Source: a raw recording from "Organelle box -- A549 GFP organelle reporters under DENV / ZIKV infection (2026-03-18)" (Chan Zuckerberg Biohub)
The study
Live A549 human lung adenocarcinoma cells, each well carrying one of six GFP-tagged organelle markers, were imaged in 3D every 6 h on a spinning-disk confocal in two uninfected wells, a Dengue-virus well and a Zika-virus well. The collection allows organelles and cell shape to be compared across these conditions.

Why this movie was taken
It is one of 16 uninfected control fields for this marker (9 Dengue and 8 Zika fields were also filmed); it was not chosen for any event. Left: GFP-tagged ATP1B3, a plasma membrane marker, as a maximum projection that may not span the full cell depth, shown with gamma 0.7; the brightest parts can saturate. Right: label-free phase reconstructed from brightfield, one plane. There is no nuclear or infection channel. Scale 0.353 µm per pixel. Only 4 frames, at 0, 6, 12 and 18 h after the first; filming began a few hours after virus was added to the infected wells. Cells can move, divide or detach unseen between frames. Contrast is fixed; bleaching, drift and focus are not corrected.

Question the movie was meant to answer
Without virus, what do the distribution and brightness of the ATP1B3 signal, and the cells' shape, number and position, look like over 18 h, and does any of these change?

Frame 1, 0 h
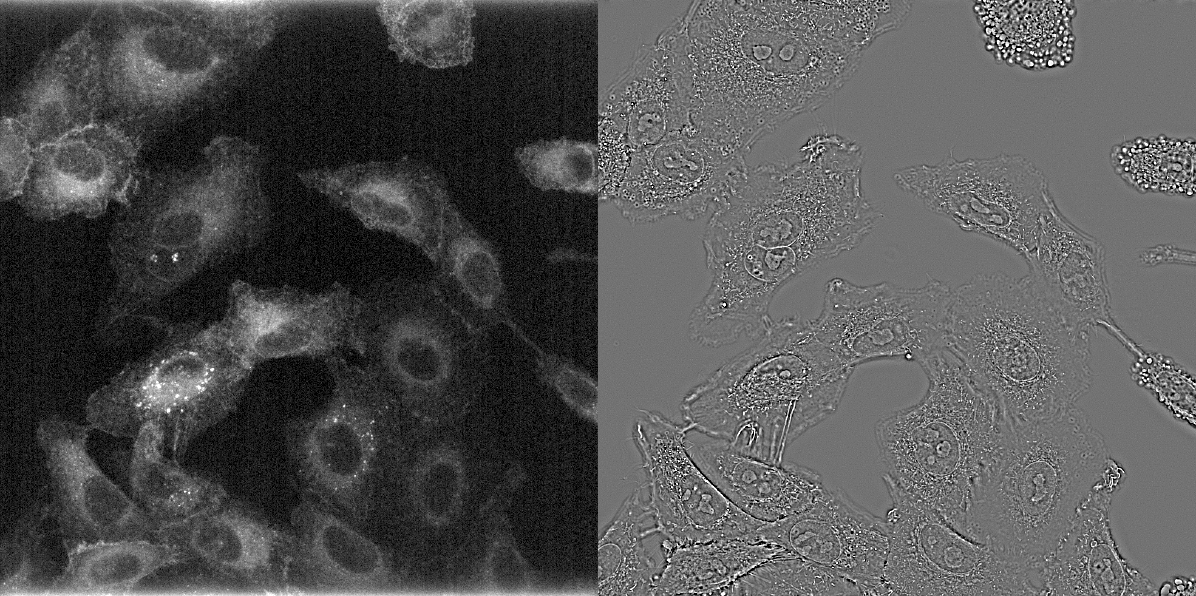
The Na,K-ATPase keeps these lung carcinoma cells' sodium low and potassium high, which sets their volume and drives membrane transport. ATP1B3 is one of its β subunits. From other work, β pairs with the catalytic α subunit in the ER, allowing the pump to leave for the Golgi and surface (PMC8192048), from which it is endocytosed and then recycled or degraded. This uninfected field gives the baseline for judging whether Dengue or Zika, which remodel the ER, alter that traffic or cell shape.

At this first time point roughly two dozen cells, some cut by the field edge, form a subconfluent, unsynchronised culture covering about two thirds of the field. Most are well spread with intact nuclei and nucleoli, and some touch neighbours; a few at the right are compact and densely granular, perhaps poorly spread or retracting. One cell appears binucleate, though two overlapping cells could look the same.

ATP1B3 outlines ruffled margins in some cells, but much signal lies around the nuclei and faintly on nuclear rims, consistent with an ER and Golgi pool, although projection through thicker cell centres also contributes. Expression varies between neighbours. A few cells carry bright juxtanuclear puncta, probably endosomes or lysosomes, so such puncta do not require infection.

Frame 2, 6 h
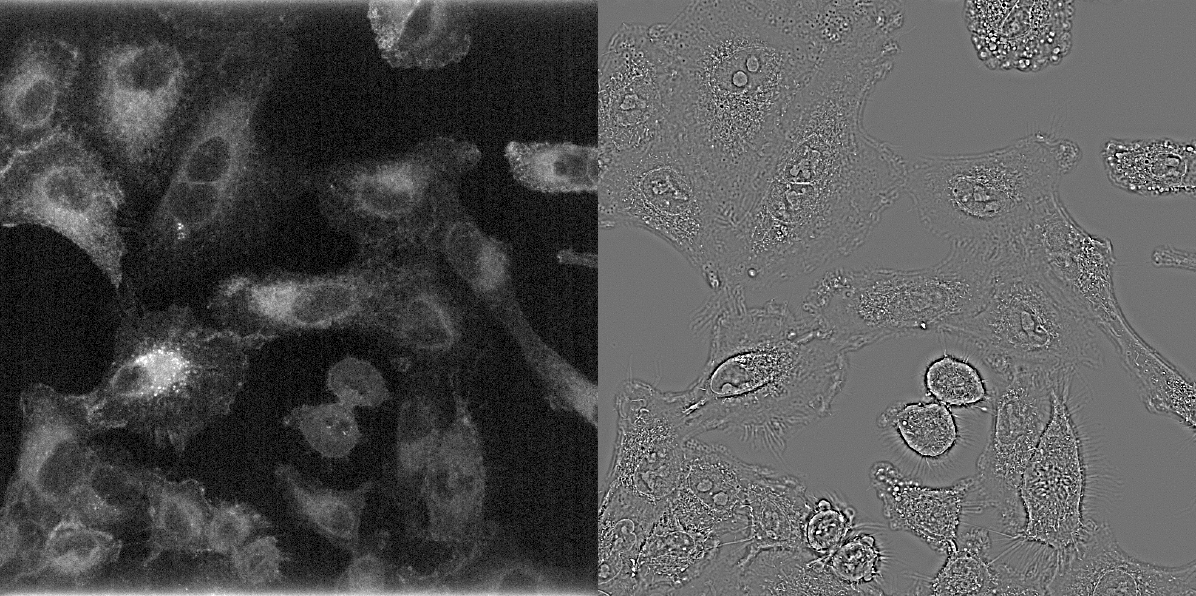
The uninfected culture is proliferating and moving, and one cell is now in mitosis. In the lower right of the culture a narrowed cell has lost its nuclear outline and nucleoli. Short, condensed chromosomes that exclude ATP1B3 lie scattered at its centre, so its nuclear envelope has broken down and it is probably in prometaphase. It is still elongated and held by radiating retraction fibres, membrane tethers left as it pulled in; in other cells these guide the daughters as they respread (PMC7614879).

Two pairs of small, rounded, touching cells nearby are probably daughters from recent divisions. The central pair lies near where a flat cell with puncta was at 0 h, but lineage cannot be traced across 6 h. Its ATP1B3 is dim and fairly even, as expected if the ER and Golgi pool has not yet reorganised around the nuclei. The lower pair, still blebbing, already has ATP1B3 around its nuclei, so it may be further out of mitosis.

The putative binucleate cell has elongated with both nuclei still pressed together, which favours one binucleate cell over two overlapping ones. The cell richest in puncta has spread a wide lamella, and its ATP1B3 vesicles have gathered on one side of the nucleus, probably by transport towards the centrosome. The granular cells at the right remain attached, which argues against rapid death. Overall ATP1B3 shows no clear field-wide shift.

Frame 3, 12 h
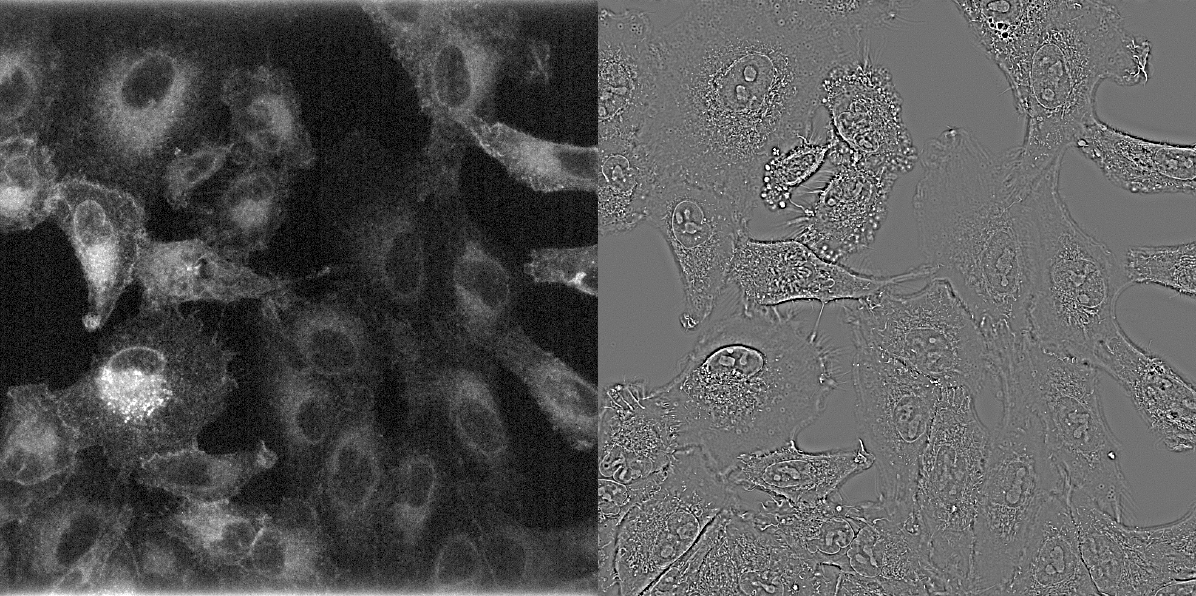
The uninfected culture keeps filling in, with more cells in view than at 6 h, and another cell is in mitosis. Beside the former binucleate cell's place, a contracted cell with long tethers has no nuclear envelope. Its condensed chromosomes fan around one bright ATP1B3 focus, as in prometaphase. The focus is probably recycling endosomes at a spindle pole, since these gather at centrosomes in dividing HeLa cells (PMC8933627), but no centrosome marker confirms it.

The central rounded pair is gone, and well-spread, equally dim cells with ATP1B3 concentrated around their nuclei occupy the area. If these include the daughters, they have flattened and rebuilt a perinuclear ER and Golgi pool within 6 h. Where the lower, blebbing pair sat, two flatter cells, possibly those sisters, now meet along a bright ATP1B3 line.

The puncta-rich cell keeps its broad lamella, and the vesicle mass capping one side of its nucleus has nearly doubled in bright area, from about 170 to 310 µm². More tagged ATP1B3 is probably accumulating in endosomes or lysosomes, although saturation and cell shape limit the comparison. Its neighbours show no such build-up, so this is not a field-wide change.

The binucleate cell is no longer recognisable. Three compact, knobbly-edged cells lie where it was; they could come from its division, including a multipolar one, or have migrated in. It could instead be the mitotic cell next to them.

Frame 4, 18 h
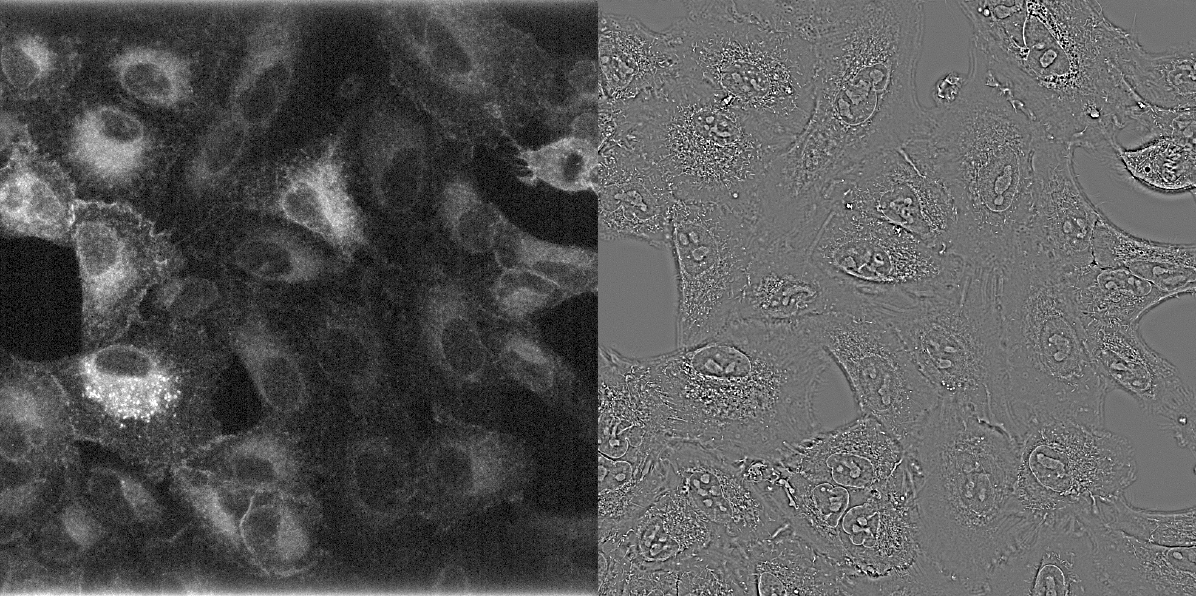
The uninfected culture is closing into a nearly continuous sheet, covering about nine tenths of the field, and is still dividing. At the right edge a bright cell is in metaphase or close to it: its condensed chromosomes form a plate that excludes ATP1B3, and fibres and spikes still tie it to its neighbours. Elsewhere cells have spread, leaving a few gaps whose smooth, concave edges suggest tension along the cell margins.

The three knobbly cells and the mitotic cell of 12 h are no longer recognisable. Flat interphase cells, one with a deeply lobed nucleus or overlapping nuclei, fill their place. This fits post-mitotic respreading better than death, though migration could have swapped the cells. Where one large cell lay at upper left, two similarly labelled cells now sit, possibly its daughters.

The tailed cell has pulled in its rear and broadened. ATP1B3 lines its ruffled free margin and brightens where it meets its neighbour, probably through membrane folding or overlap; β-subunit adhesion is established for β1 and β2 (PMC12040271), so for β3 it is only a guess. The puncta-rich cell still holds its juxtanuclear vesicles, now spread over a somewhat larger area, so this is a persistent state of one cell.

Over 18 h, cell shape, number and position changed markedly, while ATP1B3 stayed perinuclear with variable edge signal. Total signal rose as cells covered more of the field, but brightness per cell area showed no clear trend.

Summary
The Na,K-ATPase sets sodium, potassium and cell volume. Its β3 subunit, ATP1B3, is known from other work to assemble with α in the ER, pass through the Golgi to the surface, and recycle or be degraded in endosomes and lysosomes. This uninfected A549 culture divided, moved and filled in, from roughly two dozen cells covering about two thirds of the field at 0 h to roughly 35 covering about nine tenths at 18 h. At 0 h the cells were subconfluent, with ATP1B3 around nuclei, on some ruffled margins and in puncta in a few cells. At 6 h one cell was in mitosis and two rounded pairs, probably recent daughters, had appeared. By 12 h flat cells occupied the central pair's place, a second cell was in mitosis, and three compact cells lay where a binucleate cell had been. By 18 h flat cells had replaced those too, a third cell held a metaphase-like plate, and the sheet was nearly continuous. One puncta-rich cell gathered its vesicles beside the nucleus by 6 h, and the mass roughly doubled by 12 h and persisted. No clear death was caught.

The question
The movie answers partly. All four frames show ATP1B3 mainly around nuclei in interphase cells, with variable edge signal and strong differences between neighbours. Total signal rose because cells covered more of the field; brightness per cell area stayed within about 13% with no trend, and three other control fields shared no common trend. The 0 and 18 h frames show the rise in cell number and closing of gaps, and the 6 and 12 h frames show mitosis, rounding, compaction and respreading. Shape, number and position therefore change a lot without virus, as do puncta in single cells. Division certainly occurs, but its share of the rise cannot be separated from immigration at 6 h spacing, and projection, saturation and uncorrected bleaching could hide modest changes in surface or internal ATP1B3. One field cannot establish the baseline range; the other control fields are needed.

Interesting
First, the puncta-rich cell remains large and apparently single-nucleated through all frames while the culture fills in around it. It may overload its degradative pathway with tagged protein, or be a slow-cycling, senescent-like cell. Its persistence is fairly certain, the cause a guess. LAMP1 and EEA1 staining, a senescence assay and endogenous ATP1B3 labelling would test this.

Second, the three compact cells at 12 h, one clearly smaller, lie where the probable binucleate cell was at 6 h, beside a cell in mitosis whose chromosomes fan around a bright ATP1B3 focus. A multipolar division of a tetraploid cell could give the three, but they could have migrated in, and the mitotic cell could itself be the binucleate one; confidence in any lineage is low. The mitosis is fairly certain, the focus as endosomes at a spindle pole a guess. Imaging every 10 min with histone, centrosome and Rab11 markers would decide.

Third, ATP1B3 forms bright lines between some touching cells at 12 and 18 h, especially in the lower cluster, where the two cells meeting at 12 h may be sisters from the rounded pair of 6 h. These lines may reflect β-subunit adhesion, established for β1 and β2 (PMC12040271), or simply two overlapping membranes; confidence is moderate in the lines, low in adhesion. A membrane dye, full 3D stacks, and ATP1B3 knockdown with a cell-adhesion assay would separate them.

